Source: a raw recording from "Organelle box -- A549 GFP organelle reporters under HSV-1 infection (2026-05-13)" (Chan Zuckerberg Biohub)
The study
The collection films live A549 human lung adenocarcinoma cells, each well carrying one GFP-tagged organelle marker, either uninfected or given mCherry-tagged herpes simplex virus 1 (HSV-1) at MOI 3, to record organelles, cell shape, nuclei and viral signal over time.

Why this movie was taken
It is one of 16 fields from infected well B2 with this marker; 9 fields from well A2 are uninfected controls. It was not chosen for what it shows and may be uneventful. Four panels of one field: top left, GFP-GOLGA2 (Golgi apparatus marker), the archive's maximum projection, which may not span the full cell depth; top right, label-free phase computed from brightfield, one plane; bottom left, viral mCherry, which fills infected cells, one plane; bottom right, Hoechst (DNA), one plane. Spinning-disk confocal, 0.352 µm per pixel. Only 8 frames, at 0, 3, 6, 9, 12, 15, 18 and 21 h after virus addition, so cells can move, divide or detach unseen between frames. Contrast is fixed, gamma 0.7; the brightest parts can saturate. Bleaching, drift and focus are uncorrected. Fields of one well may overlap and are not independent replicates.

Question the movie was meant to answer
Do the Golgi marker, cell shape, nuclei and viral mCherry signal change over 21 h after virus addition, and if so when, how and in which cells?

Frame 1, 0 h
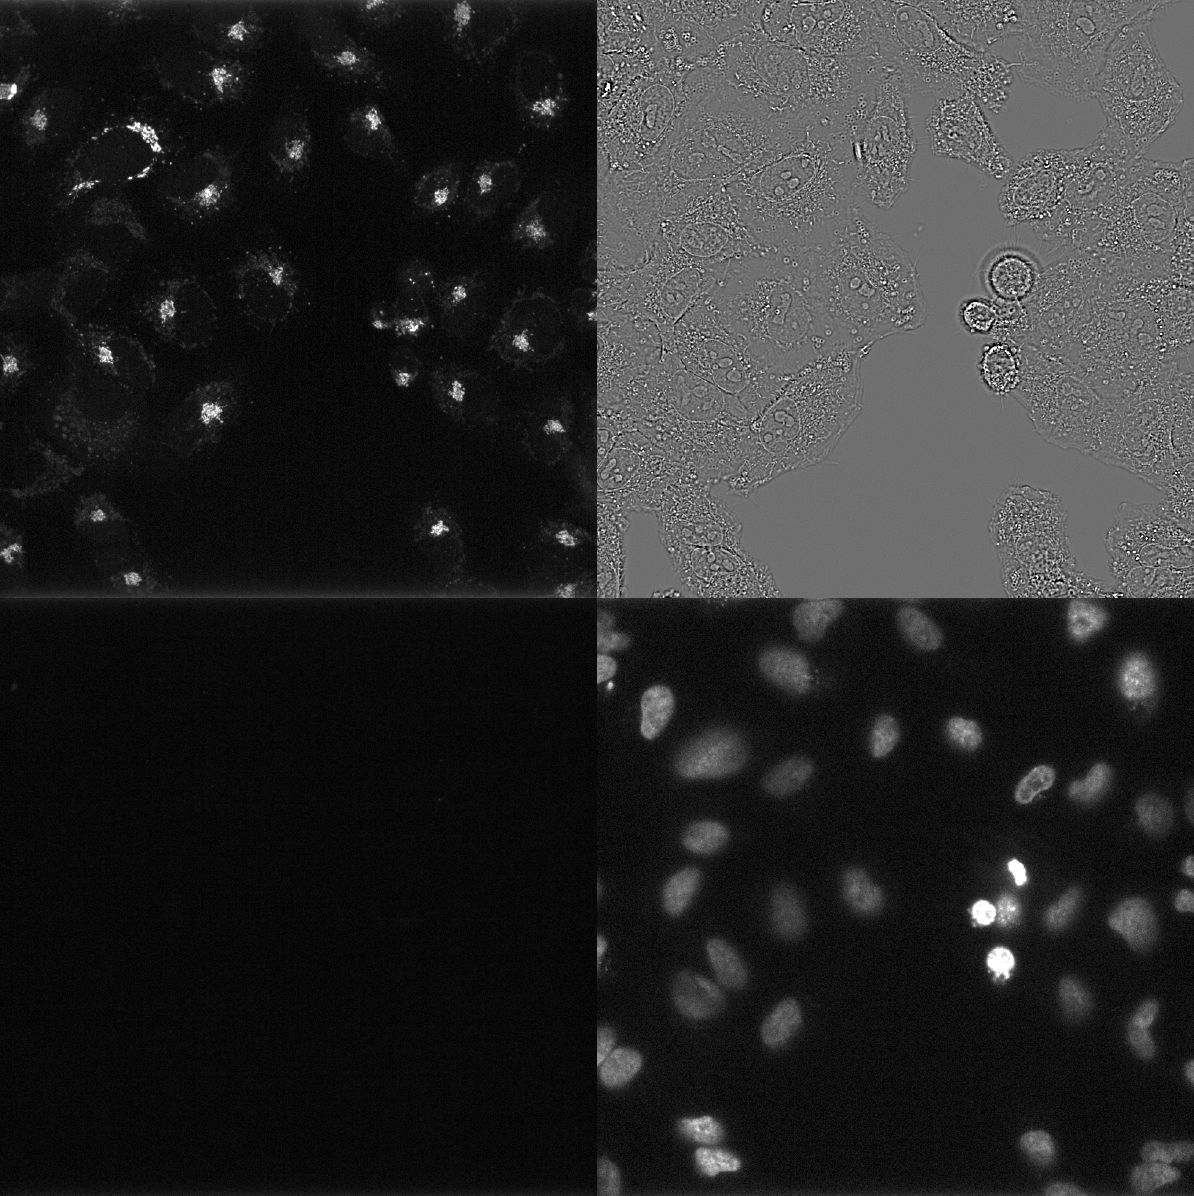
A549 cells are flat, migratory lung epithelial cells. Their Golgi stacks are normally linked into one ribbon, which dynein pulls along microtubules toward the centrosome. GOLGA2 (GM130), a cis-Golgi matrix protein, helps tether vesicles and hold the ribbon together, so GFP-GOLGA2 reports Golgi architecture. In other work, HSV-1 delivers its genome to the nucleus, replicates there, and sends capsids out to acquire envelopes from trans-Golgi and endosomal membranes, while the Golgi often fragments. The experiment asks whether and when that happens here, with mCherry marking cells that express viral genes.

At 0 h the cells show no sign of infection: mCherry is essentially at background, as expected before viral gene expression. Most cells hold a compact Golgi cluster beside an oval, evenly stained nucleus, and they spread in patches around open substrate. Baselines already differ, since one large cell has its Golgi strung out around its nucleus, as some uninfected control cells also do. Marker levels also vary between cells.

A few rounded cells with condensed DNA border the gap. The uppermost is probably in metaphase, because its DNA forms a short bar and its Golgi signal is only scattered puncta, matching mitotic Golgi disassembly. The two small cells below it have round, bright nuclei but keep compact Golgi clusters, which speaks against mitosis; they may be stressed or dying. Rounding this early cannot be credited to the virus.

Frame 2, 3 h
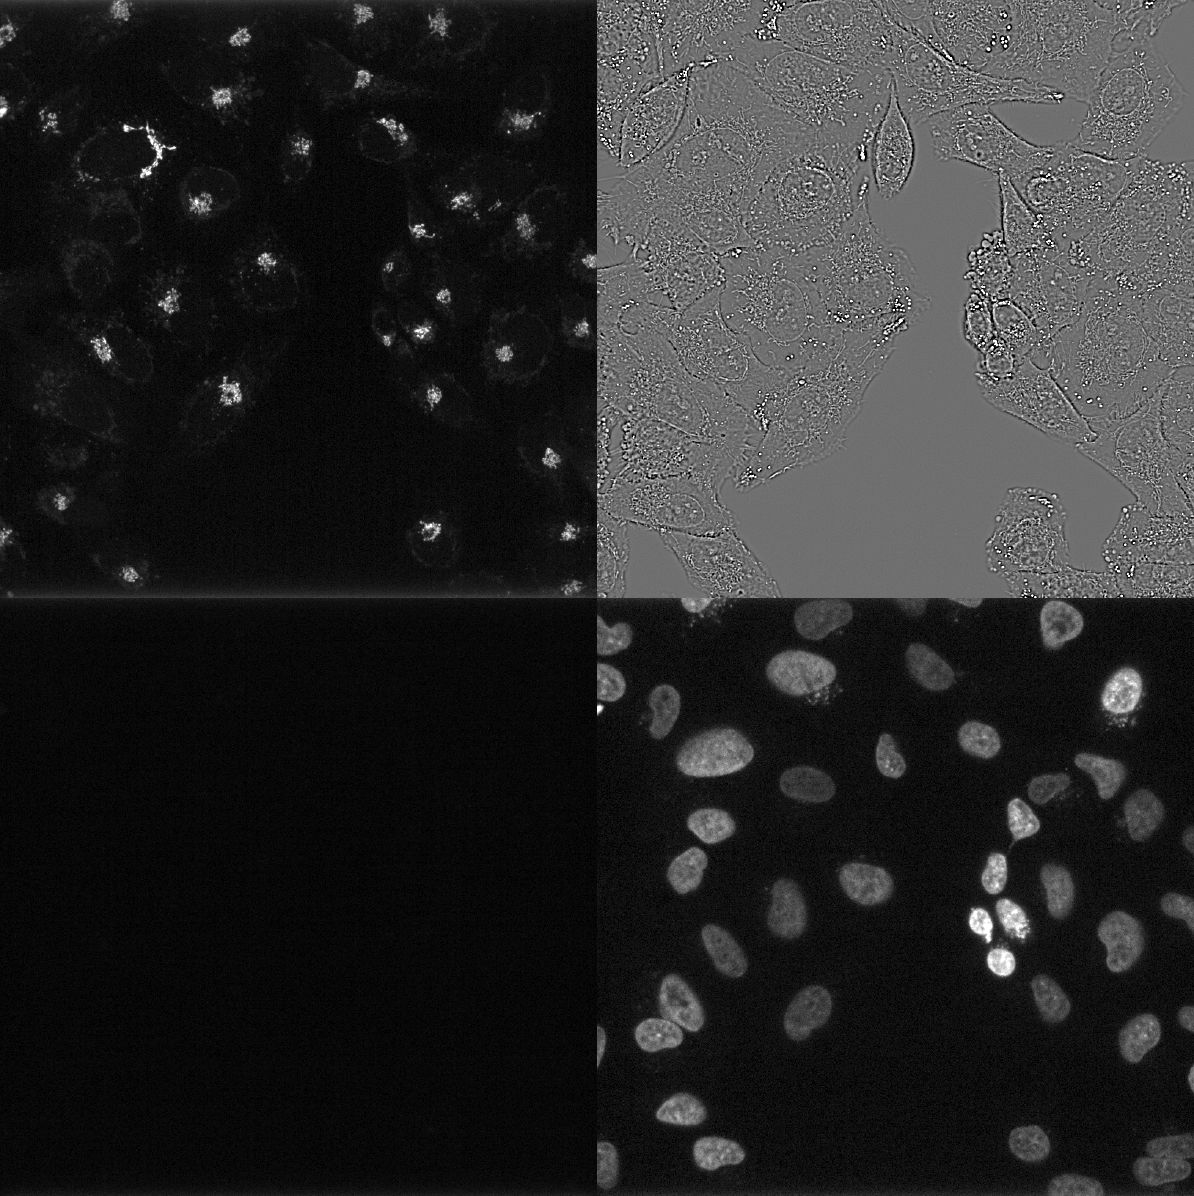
Mitosis finishes here with no detectable viral expression. The metaphase cell has probably divided: two nuclei with decondensed chromatin now sit near its former place, joined by a fine Hoechst-positive thread, which suggests a chromatin bridge left by incomplete chromosome separation. The upper nucleus has a compact GOLGA2 cluster beside it, as expected when Golgi fragments regroup after mitosis, while the lower one has only weak signal and sits among blebs, so its health is uncertain. Three hours unseen makes this lineage an inference. The small condensed nuclei just below are somewhat less bright and their cells less rounded, which argues against immediate death; their Golgi stays compact as at 0 h, so mitotic exit is not a good explanation either.

mCherry stays at background. Virus may already have entered, but reporter protein has not built up detectably. Most cells keep compact Golgi and go on migrating, with some stretching or narrowing at the gap. The large cell's perinuclear Golgi has gathered mainly on one side, so its dispersal is not progressing. Nuclei look crisper mostly through better focus, so their texture is not evidence of infection.

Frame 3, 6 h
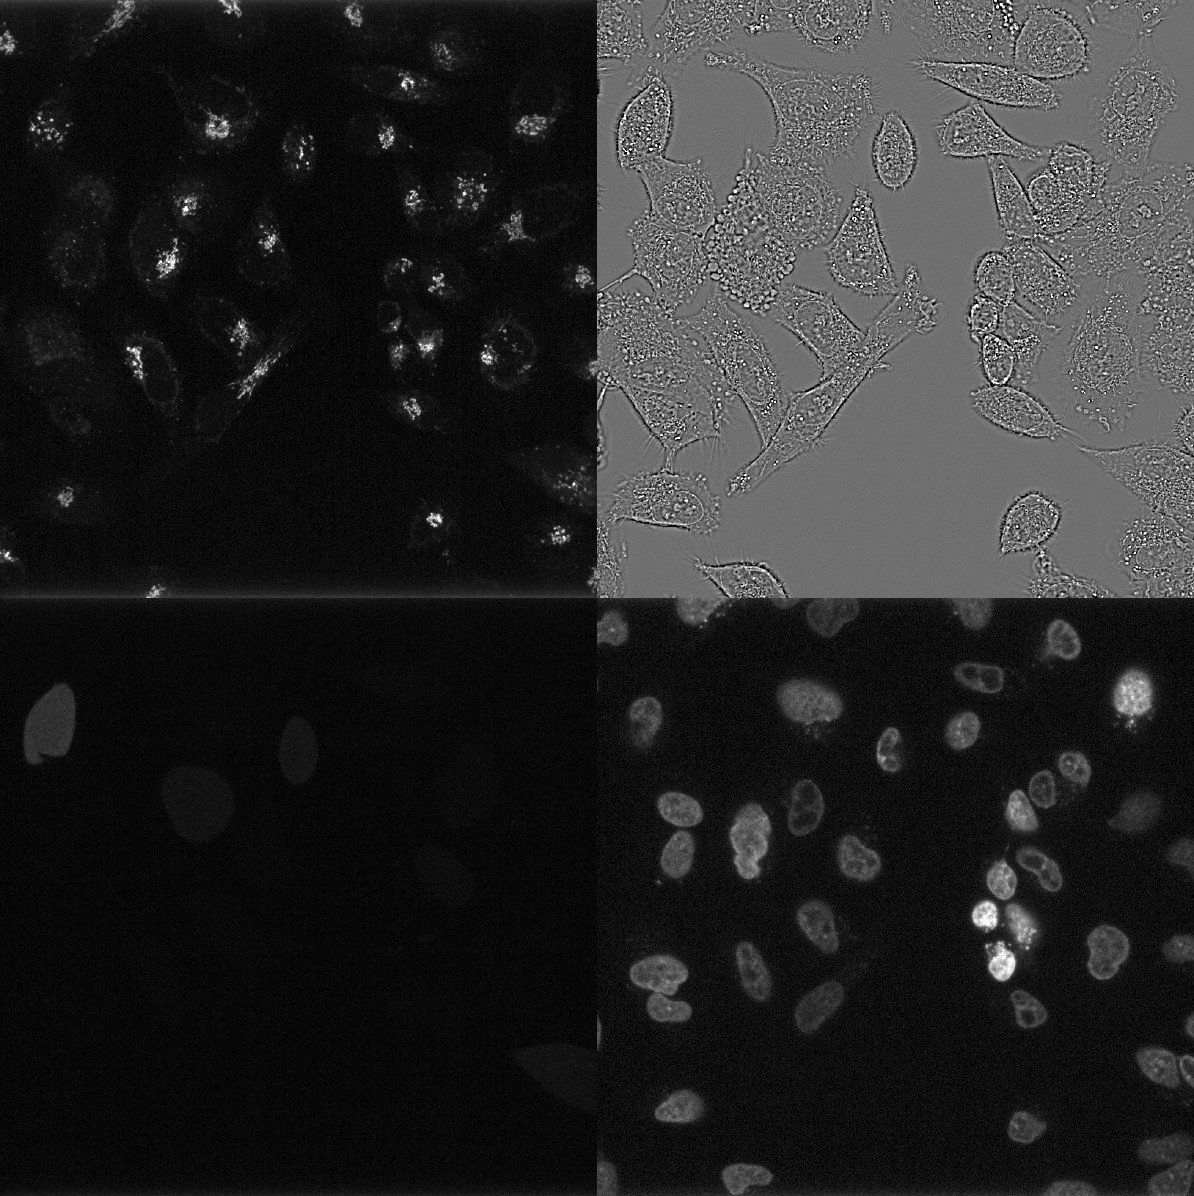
Viral gene expression becomes detectable over this interval. mCherry rises in one retracted cell at the upper left, more weakly in a rounded cell and the small spindle-shaped cell by the gap, and faintly in a few others. This unevenness may reflect differences in viral dose or in the timing of expression.

Nuclei change too: in the clearest mCherry-positive cells, Hoechst-stained DNA is pushed toward the rim around darker pockets. That pattern fits HSV-1 replication compartments displacing host chromatin. Similar nuclei with little or no visible mCherry suggest that the reporter underestimates infection.

GOLGA2 breaks into scattered puncta in the brightest and spindle-shaped cells, but stays clustered in the mCherry-positive rounded cell, so Golgi dispersal does not strictly track reporter level. Many cells retract, probably through weakened adhesion or cytoskeletal contraction, and gaps open; uninfected control cells spread over the same interval, so infection is the likely cause. The large cell with perinuclear Golgi is probably now the heavily blebbed one with a lobed nucleus, though without clear mCherry. The condensed nuclei near the chromatin bridge remain small and bright in intact cells, so these cells are neither newly divided nor yet breaking up.

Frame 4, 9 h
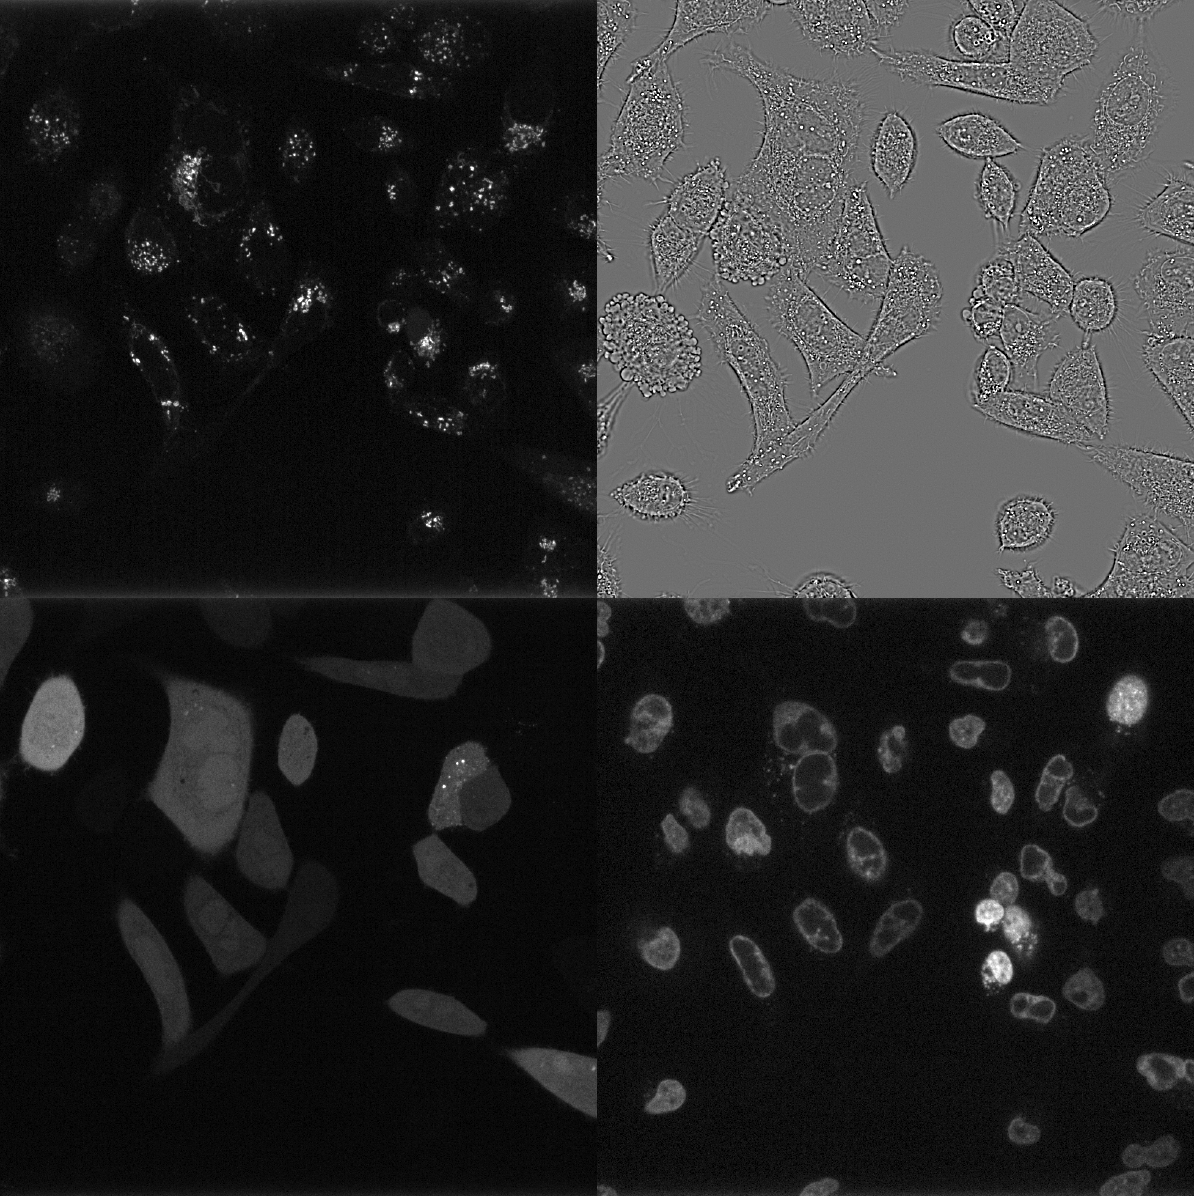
Viral gene expression accelerates and spreads across the field: mCherry strengthens in cells already positive at 6 h and appears in many others. More nuclei now have a thin rim of Hoechst-stained DNA around large dark interiors, consistent with expanding replication compartments. Some already looked this way before mCherry was evident, supporting reporter lag.

The rounded mCherry-positive cell has probably fused with its larger neighbour. Nearly even mCherry now surrounds two nuclei within one outline, and their separate GOLGA2 clusters have become one broad mass. HSV-1 glycoproteins can drive such fusion, though the event itself was unseen. An adjoining pair farther right keeps a sharp step in mCherry, so contact alone has not mixed their cytoplasm.

GOLGA2 is more dispersed in several positive cells, notably the elongated one, where a compact cluster has become beads along its length. The lobed-nucleus cell blebs less, while another mCherry-poor cell at the left edge rounds and blebs heavily, so blebbing does not track reporter level.

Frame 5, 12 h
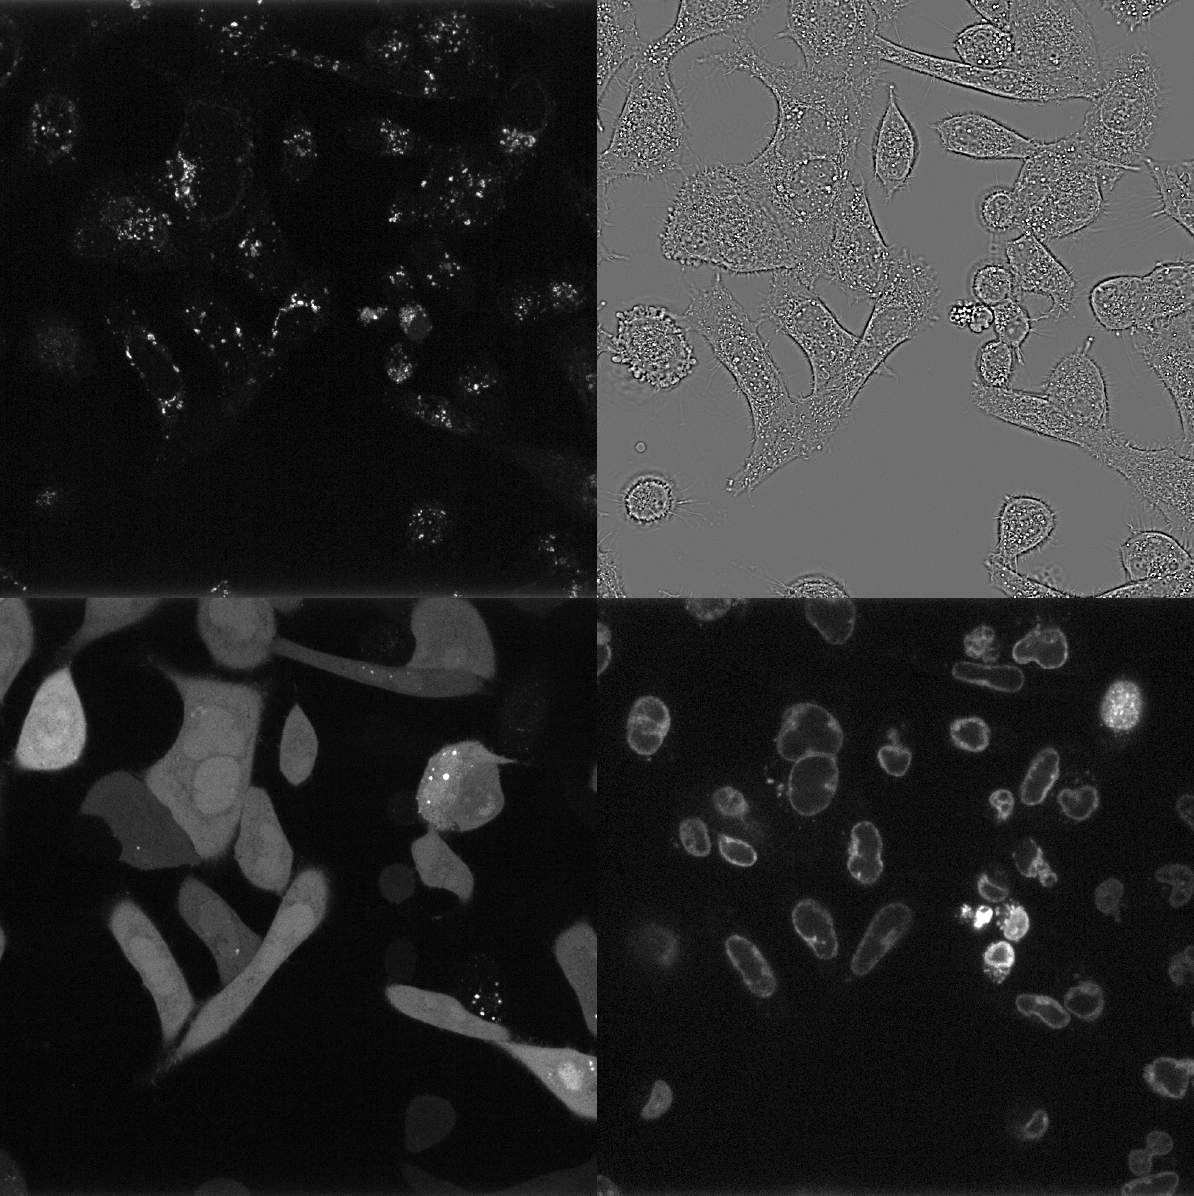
Viral gene expression now reaches more cells, and cell fusion may contribute in places. The lobed-nucleus cell, its blebs largely smoothed, shares one spread outline with its two small neighbours. Newly detectable, even mCherry surrounds two of the three nuclei there, with a broad scatter of GOLGA2, so it may have merged with one neighbour, although both profiles could be lobes of its own nucleus. The third nucleus sits in a notch almost without mCherry, so that cell remains separate. The sharp border with the brighter binucleate syncytium argues against cytoplasmic mixing there. In the pair farther right, the mCherry step has eased from about twofold to about 1.5-fold; the dimmer cell's own expression could explain this as well as partial mixing.

Reporter production keeps climbing, most steeply in the long-tailed cell, where nuclear mCherry rises about ninefold while its compact Golgi becomes an arc of fragments around the nucleus. Several nuclei now exceed their cytoplasm in mCherry, and rim-like chromatin is widespread, consistent with advancing replication.

In the cluster by the gap, one small condensed cell has broken into blebbed fragments with bright DNA pieces, probably apoptosis. It has no detectable mCherry, so infection need not be the cause. Its neighbours stay intact and form chromatin rims, so the group does not share one fate.

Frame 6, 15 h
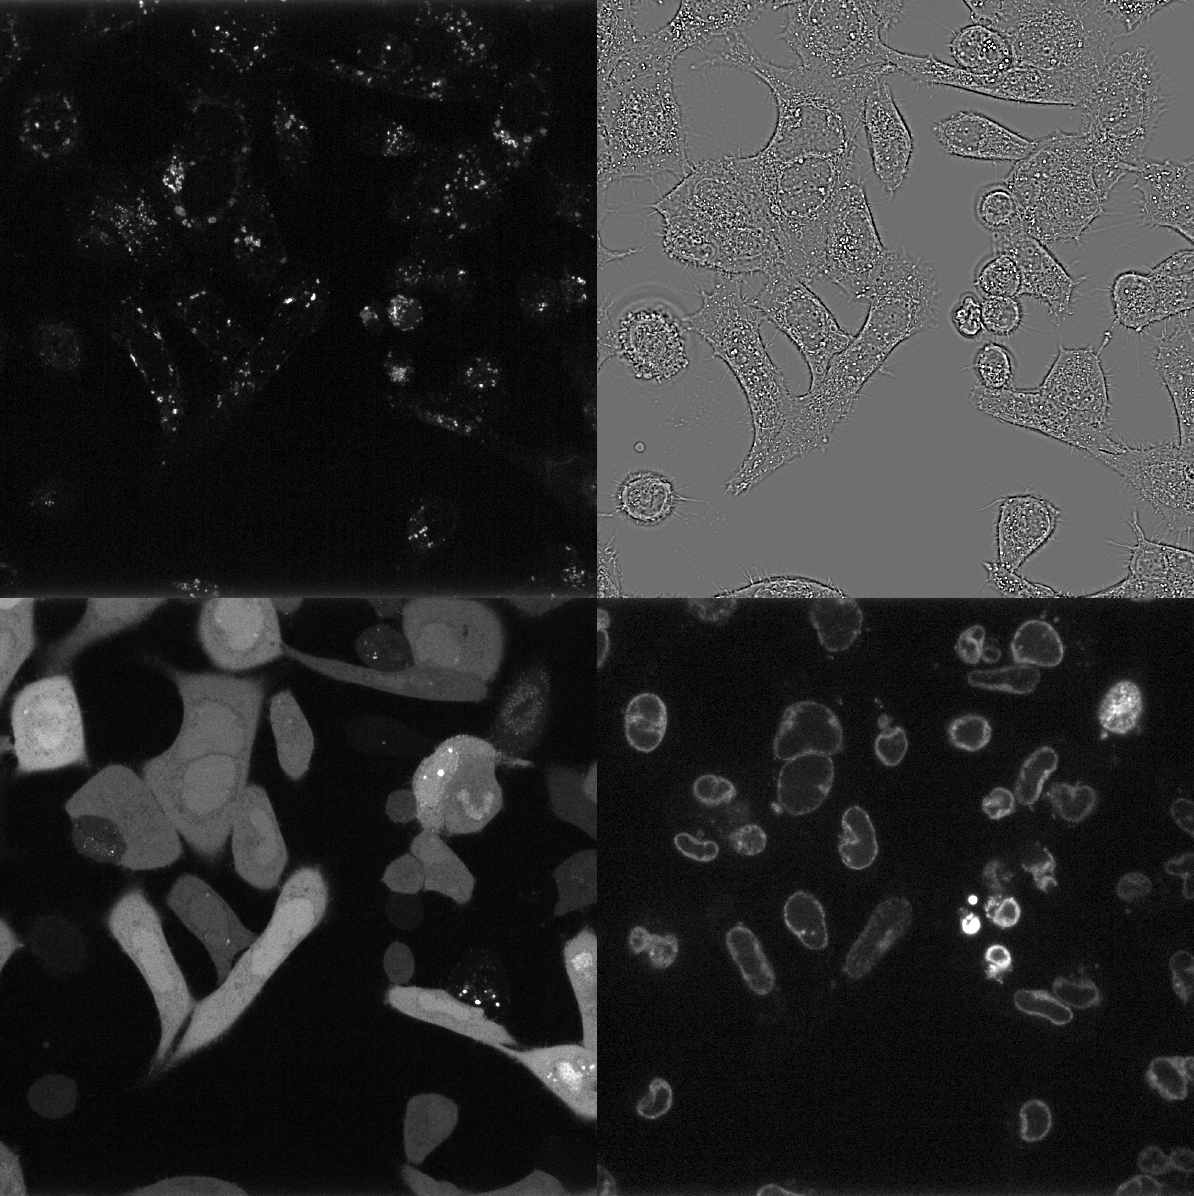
Late-expressing cells are now catching up. mCherry rises in several small rounded cells bordering the gap and in a rounded cell at the upper right. It also strengthens, in a granular pattern, in a neighbouring cell whose nucleus still has bright, speckled chromatin rather than a rim. Slow first-round infection or secondary spread could explain the delay. In the long-tailed cell, viral expression climbs further while its Golgi arc has broken into beads strung along its length. Loss of microtubule-based clustering is one possible cause; in other work the viral protein ICP0 dismantles microtubules [PMC2882321].

Cell boundaries mostly hold. The small cell in the notch now expresses weakly, as a distinct rounded body much dimmer than the possibly fused cell beside it, whose mCherry is even over both nuclear profiles. It probably just overlaps that neighbour. In the pair farther right, an mCherry step persists, which weakens the case for partial mixing. The bright binucleate cell still looks like one syncytium.

The dying cell's DNA has collapsed into smooth, bright balls, supporting apoptosis. Elsewhere several infected cells remain attached or have re-spread, so retraction is partly reversible.

